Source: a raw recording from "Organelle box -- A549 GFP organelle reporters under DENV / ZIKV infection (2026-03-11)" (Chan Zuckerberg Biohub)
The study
Live A549 human lung adenocarcinoma cells, each well carrying one GFP-tagged organelle marker, are imaged in 3D every 6 h on a spinning-disk confocal, uninfected (two replicate wells) or infected with dengue or Zika virus.

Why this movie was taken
It is one of 9 fields of the dengue well C3 for the PNPLA2 marker; matching fields come from Zika well D3 (9) and uninfected wells A3 and B3 (17). The collection allows organelle comparison across conditions; this field was not chosen for what it shows. Left panel: GFP-tagged PNPLA2, a marker for lipid droplets, as a maximum projection that may not span the whole cell depth (gamma 0.7, fixed contrast, brightest parts can saturate). Right panel: the same field in label-free phase, one plane. Scale 0.353 µm per pixel. Only 4 frames, 0, 6, 12 and 18 h after the first; filming began a few hours after virus was added, exact delay and dose not given. No channel reports which cells are infected. Cells can move, divide or detach unseen between frames. Bleaching, drift and focus are uncorrected. Fields of one well may overlap and are not independent replicates.

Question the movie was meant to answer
In a dengue-exposed well, do the GFP-PNPLA2 signal and the cells' number, shape and appearance change over 18 h, and if so how?

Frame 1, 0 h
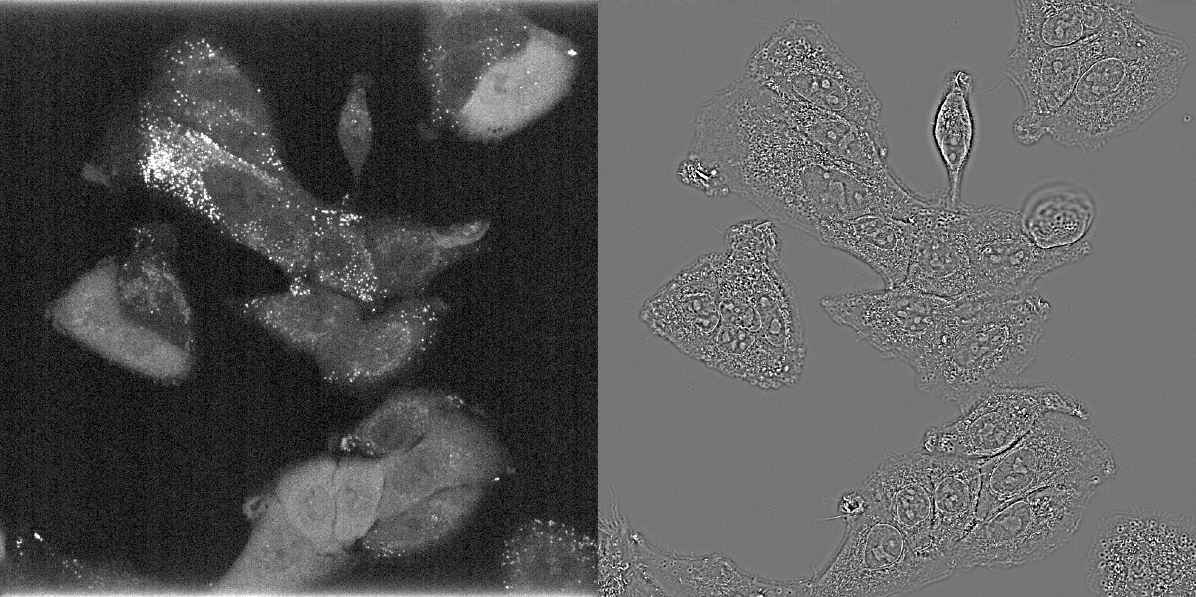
These A549 lung carcinoma cells carry GFP-tagged PNPLA2 (ATGL), the lipase that docks on lipid droplets and makes the first cut in stored triglyceride, freeing fatty acids for membranes, signalling and mitochondrial oxidation. PNPLA2 exchanges between cytosol and droplet surface, so puncta report droplet-bound enzyme and haze the unbound pool; neither directly measures fat content or lipase activity. In other work, dengue remodels ER into replication sites, its capsid binds droplets, and infection can trigger lipophagy. The movie asks whether droplet-associated PNPLA2 and cell health shift in that setting.

A few hours after virus addition, the cells are mostly flat, spread and joined in small islands, with intact nuclei and nucleoli in phase. PNPLA2 is strikingly uneven: one cell in the upper island packs dense puncta toward one end, neighbours hold scattered, often peripheral ones, and several cells in other islands show bright, nearly uniform signal with few puncta. That probably reflects differing tag expression and droplet load; without an infection reporter, it cannot be assigned to virus. One slender, spindle-shaped cell is weakly spread, and a rounded cell beside the central island, with almost no GFP, could be mitotic, detaching or dying, perhaps lying above the projected depth.

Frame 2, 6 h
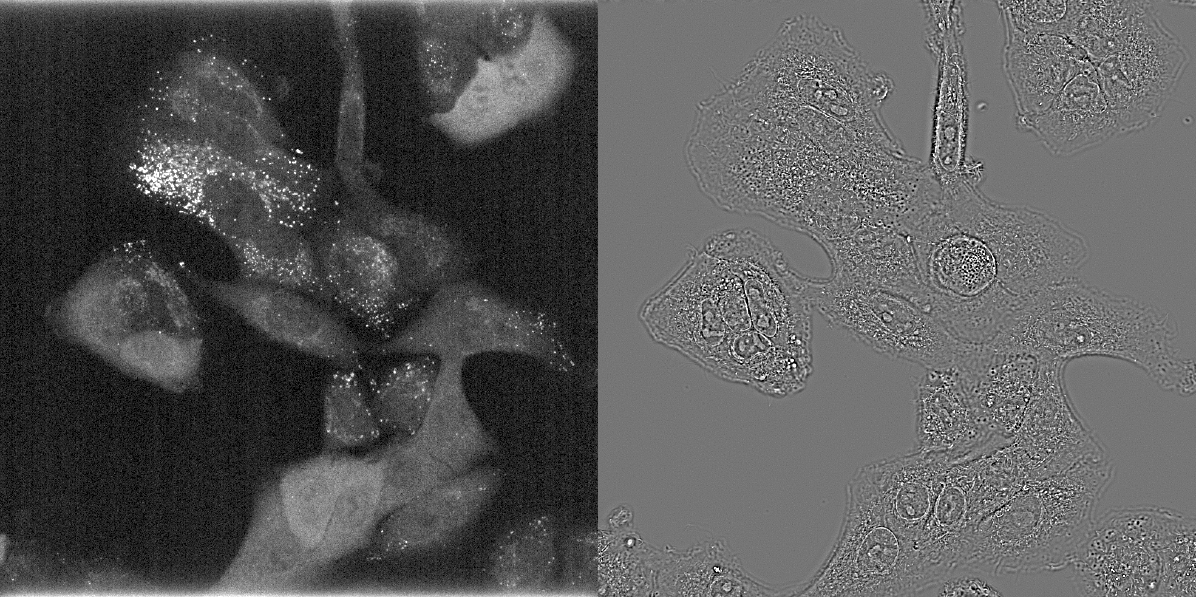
The cells remain adherent and motile, remodelling their contacts over these 6 h without widespread rounding or loss. The lower pair of the central island has given way to a stretched cell reaching the left-hand island and a broad cell that helps bridge to the lower island. The spindle-shaped cell has lengthened and broadened the thin contact it already had with the central island. Two small, similarly punctate cells between the central and lower islands could be daughters of an unseen division, since the cell with peripheral puncta that capped the lower island is gone, but migration cannot be excluded.

PNPLA2 remains on many puncta in the richest cell, where those beyond the nucleus, on the side away from the dense cluster, have more than doubled. That probably reflects droplet transport or new enzyme docking, and gives no sign of wholesale droplet loss here. Outside this cell, puncta have begun to thin, most clearly in the central island.

The rounded cell beside the island is gone from that spot. A round, granular profile about 22 µm across now lies within the island, where a flat punctate cell sat, and it keeps PNPLA2 puncta in and below it. It is therefore more likely that resident, rounding for mitosis or under stress, than the earlier rounded cell relocated, which showed almost no GFP. None of this is specific to dengue.

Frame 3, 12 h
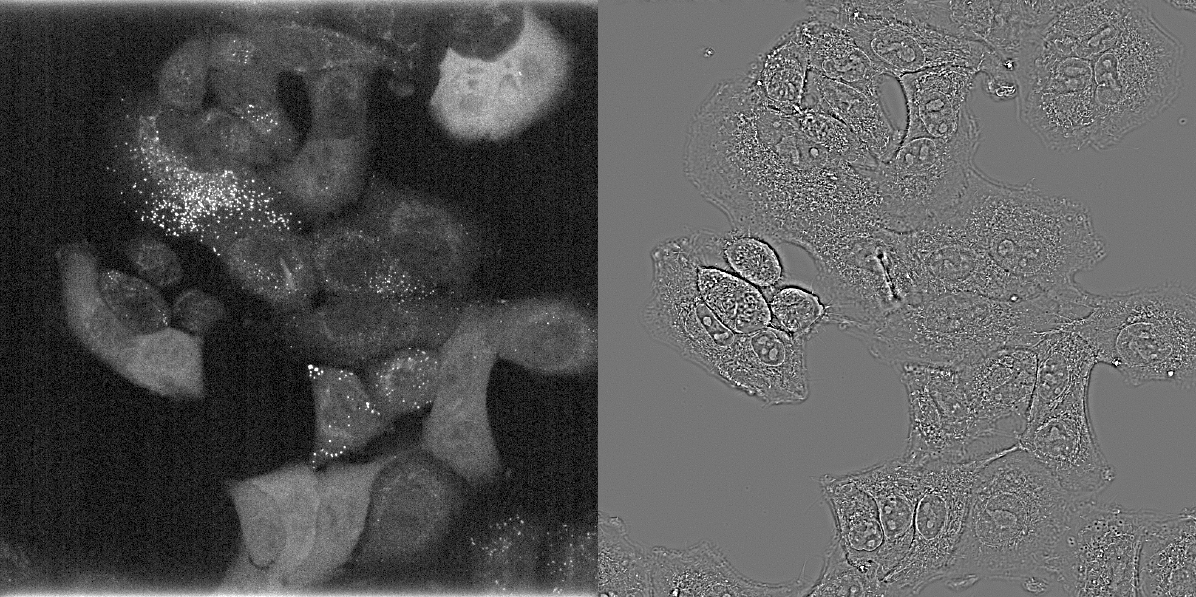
The culture is still growing and rearranging, with more cells packed into the field and no visible wave of death; cells now cover about 64% of the field, up from 57% at 6 h. Where the granular profile lay in the central island, flat cells now show intact nuclei. That argues against a dying cell, but the number of cells around the spot has not clearly risen, so it may have rounded only temporarily; a division remains possible because I can't trace its descendants. Next to it, a dense bar about 20 µm long crosses a cell that is still flat, with a nucleus-like shadow beside it, and PNPLA2 is enriched along the bar. A metaphase plate is unlikely: the cell has not rounded, and in a rounded metaphase cell of an uninfected field PNPLA2 is dimmer over the chromosomes. A membrane fold or rigid inclusion fits better. The spindle-shaped cell is gone from its spot, and extra cells surround a gap in the upper island, through migration, division or both. Three compact, poorly spread cells in the left-hand island may be recent daughters, recruits or stressed cells.

PNPLA2 still densely coats droplets in the richest cell, now gathered more centrally. Puncta have thinned at the upper island's margin, in the central island and on the bridging side, while one small cell carries larger, brighter ones at its corners. Droplet turnover, enzyme release or cell replacement could explain this patchwork; a shared dengue response is not evident.

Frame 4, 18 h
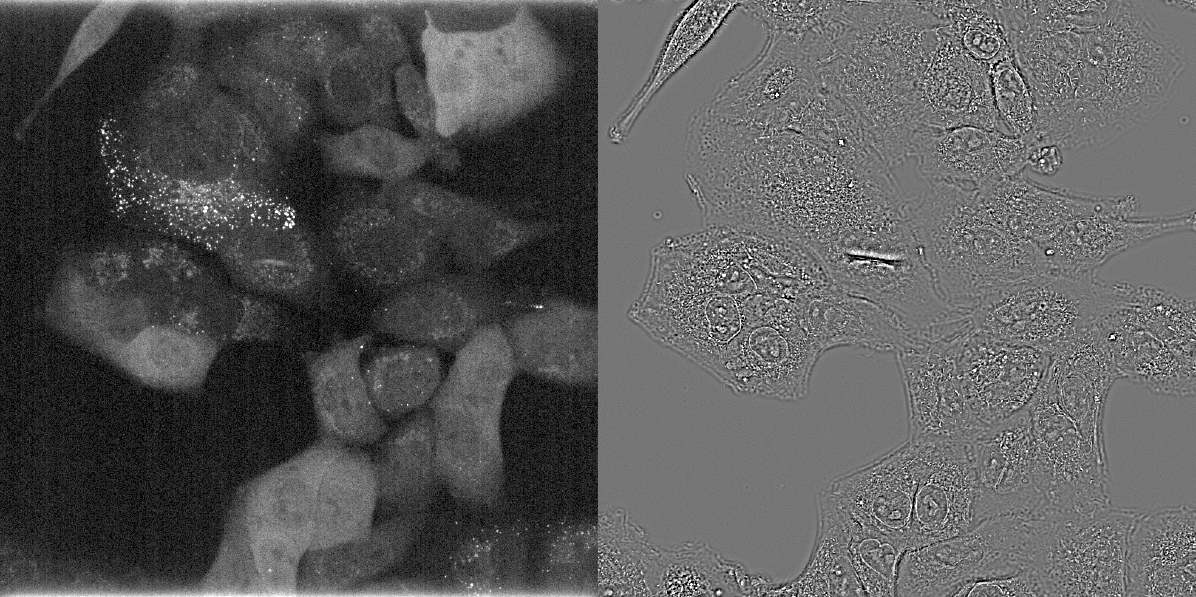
The culture ends the interval viable and more cohesive: cells have closed the gap in the upper island, cells now cover about 71% of the field, and the three compact cells on the left have given way to flat cells with intact nuclei. They were therefore more likely recent daughters or temporarily rounded than dying. A new spindle-shaped cell has entered at the upper edge.

The dense bar persists at the same length, about 20 µm, but lies some 60° from its earlier orientation in what is probably the same flat cell. PNPLA2 is still enriched along it, and a nucleus-like shadow lies alongside. Persistence over 6 h without rounding further favours a membrane fold or rigid inclusion over arrested mitosis.

The richest cell keeps its PNPLA2 puncta, now in an arc with larger ones clustered at one end, perhaps grown, fused or crowded droplets. Puncta have dwindled further in the central island and now also in the small cells below, while the diffuse signal of the uniformly bright cells has fallen by no more than about a quarter, so bleaching alone is a poor explanation. Droplet consumption, enzyme release or cell replacement could do this. Uninfected fields also fill in and some lose puncta, so dengue cannot be credited, and no cytopathic wave appears by 18 h.

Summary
PNPLA2 moves between the cytosol and the lipid droplet surface, where it starts triglyceride breakdown, so puncta mark docked enzyme and haze mainly the unbound pool. At 0 h, A549 cells in small islands differed sharply: one carried dense puncta at one end, others had few, and several were bright and nearly uniform. By 6 h the cells had rebuilt their contacts, the richest cell's puncta extended past its nucleus, and puncta elsewhere had begun to thin. A punctate central-island resident had probably rounded up by 6 h; at 12 h flat cells held that spot, fitting temporary rounding or an unseen division, and more cells were packed into the field. Two small cells between islands carried bright puncta, larger in one. By 18 h the upper gap had closed, the compact left-hand cells had given way to flat ones, and puncta had dwindled in the central island and small cells. The richest cell still held its puncta in an arc. The population stayed adherent, motile and apparently growing.

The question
This movie answers it partly. Cells covered about 51, 57, 64 and 71% of the field at the four times, through division, migration, spreading or all three. Most cells remain flat with intact nuclei; rounded, compact and spindle-shaped cells are few and mostly transient, and no cytopathic wave appears (0 to 18 h). PNPLA2 changes cell by cell: the richest cell keeps and moves its puncta, while detectable puncta elsewhere fall at every step, from about 420 to 160, with the two small cells losing theirs only after 12 h. Uniform dimming of 20%, close to the change in the bright cells, would remove only about a quarter of them, but focus and cell replacement still limit the reading. Whole-field puncta fell about 40% here and 41 to 53% in two other fields of the dengue well. Three uninfected fields ranged from a 42% fall to a 12% rise, and they also filled in. The ranges overlap, there is one dengue well and no infection reporter, so none of this can be attributed to dengue. Other work found about threefold more droplets in dengue-infected BHK cells at 48 h [PMC2760139], and autophagy-dependent droplet loss in other infected cells [PMC3185800], so even the expected direction is not fixed.

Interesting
1. The brightest cells keep a nearly uniform signal with few puncta throughout. Excess tagged enzyme may outstrip droplet surface, or these cells may hold few droplets. The pattern is clear, the cause uncertain. Neutral-lipid staining and oleate feeding would separate these, with tag levels measured per cell.

2. The richest cell keeps many puncta for 18 h but rearranges them, ending with larger ones clustered at one end, while puncta elsewhere decline. This could be transport along microtubules, fusion or growth. I am fairly sure of the redistribution, not its mechanism. Minute-scale 3D imaging with a lipid dye, with and without nocodazole, would test it.

3. A dense bar about 20 µm long, enriched in PNPLA2, lasts from 12 to 18 h in a flat cell and changes orientation. A metaphase plate is unlikely, because an uninfected metaphase cell is round and dimmer for PNPLA2 over its chromosomes. A fold or inclusion is likelier, with low confidence as to which; it may not even be the same structure. A live DNA dye, membrane label and z-stacks would decide.

